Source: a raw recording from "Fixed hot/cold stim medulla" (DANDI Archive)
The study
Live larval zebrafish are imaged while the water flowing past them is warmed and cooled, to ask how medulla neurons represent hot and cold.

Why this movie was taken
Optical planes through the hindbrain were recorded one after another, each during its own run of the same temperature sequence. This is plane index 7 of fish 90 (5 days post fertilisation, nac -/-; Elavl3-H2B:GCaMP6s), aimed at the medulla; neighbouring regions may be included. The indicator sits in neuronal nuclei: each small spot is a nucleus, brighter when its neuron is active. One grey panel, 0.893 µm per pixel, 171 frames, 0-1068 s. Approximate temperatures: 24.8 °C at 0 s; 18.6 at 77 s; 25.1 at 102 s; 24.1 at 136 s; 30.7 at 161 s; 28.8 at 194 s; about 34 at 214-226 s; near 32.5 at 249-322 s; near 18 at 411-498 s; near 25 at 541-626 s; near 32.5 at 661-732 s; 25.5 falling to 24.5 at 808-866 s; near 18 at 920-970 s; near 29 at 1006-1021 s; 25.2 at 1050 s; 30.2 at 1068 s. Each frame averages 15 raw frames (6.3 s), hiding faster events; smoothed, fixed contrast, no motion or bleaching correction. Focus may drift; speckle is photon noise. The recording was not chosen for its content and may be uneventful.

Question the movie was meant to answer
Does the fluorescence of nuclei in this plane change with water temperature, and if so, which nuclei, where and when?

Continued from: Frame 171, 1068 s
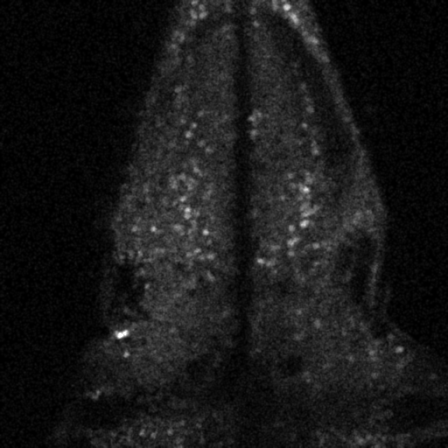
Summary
In other larval zebrafish work, trigeminal afferents carry temperature signals to hindbrain neurons that shape swimming. Here, nuclear calcium probably reports at least two neighbouring populations. In paired medulla columns, nuclei brightened as the water passed about 30-31 °C in both strong warm periods (half-risen near 160 and 655 s). Lateral and medial cells followed together, near 213-219 and 683-692 s. Column activity outlasted the warmth: it was still substantial at 421 s in 18 °C water and at 829 s near 25 °C. A brief warming to 29 °C recruited the columns only weakly.

Cooling brightened a patch beside the rostral dark pocket in all three cold periods (57-88, 408-509 and 904-980 s), with many of the same nuclei recurring. It dimmed partly during the two cold holds and switched off each time the water rewarmed past about 20-22 °C, which fits a cold signal with adaptation.

Not all activity fits: large rostrolateral neurons brightened as water cooled out of warmth (358-421 and 766-804 s), and columns became visible in the cold at 936-980 s. Thermal history, motor state or focus probably also matters.

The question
Yes for two groups, with limits. Column nuclei on both sides brighten with strong warming, and the patch with cold. Recordings of neighbouring planes in this fish, made in separate runs, repeat both patterns. The plane shifts with temperature or movement, notably at 157, 226, 371, 779-785 and 1011 s, and landmark nuclei at 270 and 760 s differ from those at 0 and 440 s, so shifts can mimic recruitment. Matched views still support calcium: tissue at 477-509 and 967-980 s resembles that at 559-609 s, yet the patch is bright only in the cold, and the columns rise gradually at 653-666 s with positions held. Absolute temperature, its change and motor drive remain incompletely separated.

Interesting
1. *Warm recruitment has two steps.* Columns lead, and lateral and medial cells follow about 30-60 s later in both strong warm periods. This could reflect a higher threshold, slow integration or downstream recruitment. Confidence is moderate for the delay and low for the cause, because the second step coincides with shifts. Volumetric imaging with tail tracking, then column ablation, would test it.

2. *The cold patch adapts but lasts.* A core stays active through about 90 s at 18 °C, while other cells fade sooner. It is one-sided here, but a plane nearer the other end of this fish's stack showed it on both sides and stronger on the opposite one, so tilt probably explains the asymmetry. Confidence is moderate. Ramps at different rates and long cold steps would separate cold from cooling.

3. *Large rostrolateral neurons brighten on cooling out of warmth.* Their second rise began before the presumed movement at 779 s, both peaked about when cooling ended, and a neighbouring plane did the same. However, they also brightened near 283 s in steady warmth and not during cooling from 25 °C. Confidence is low to moderate, since movements and focus changes recur at similar times. Temperature steps during paralysis, with fictive swimming recorded, would distinguish these causes.

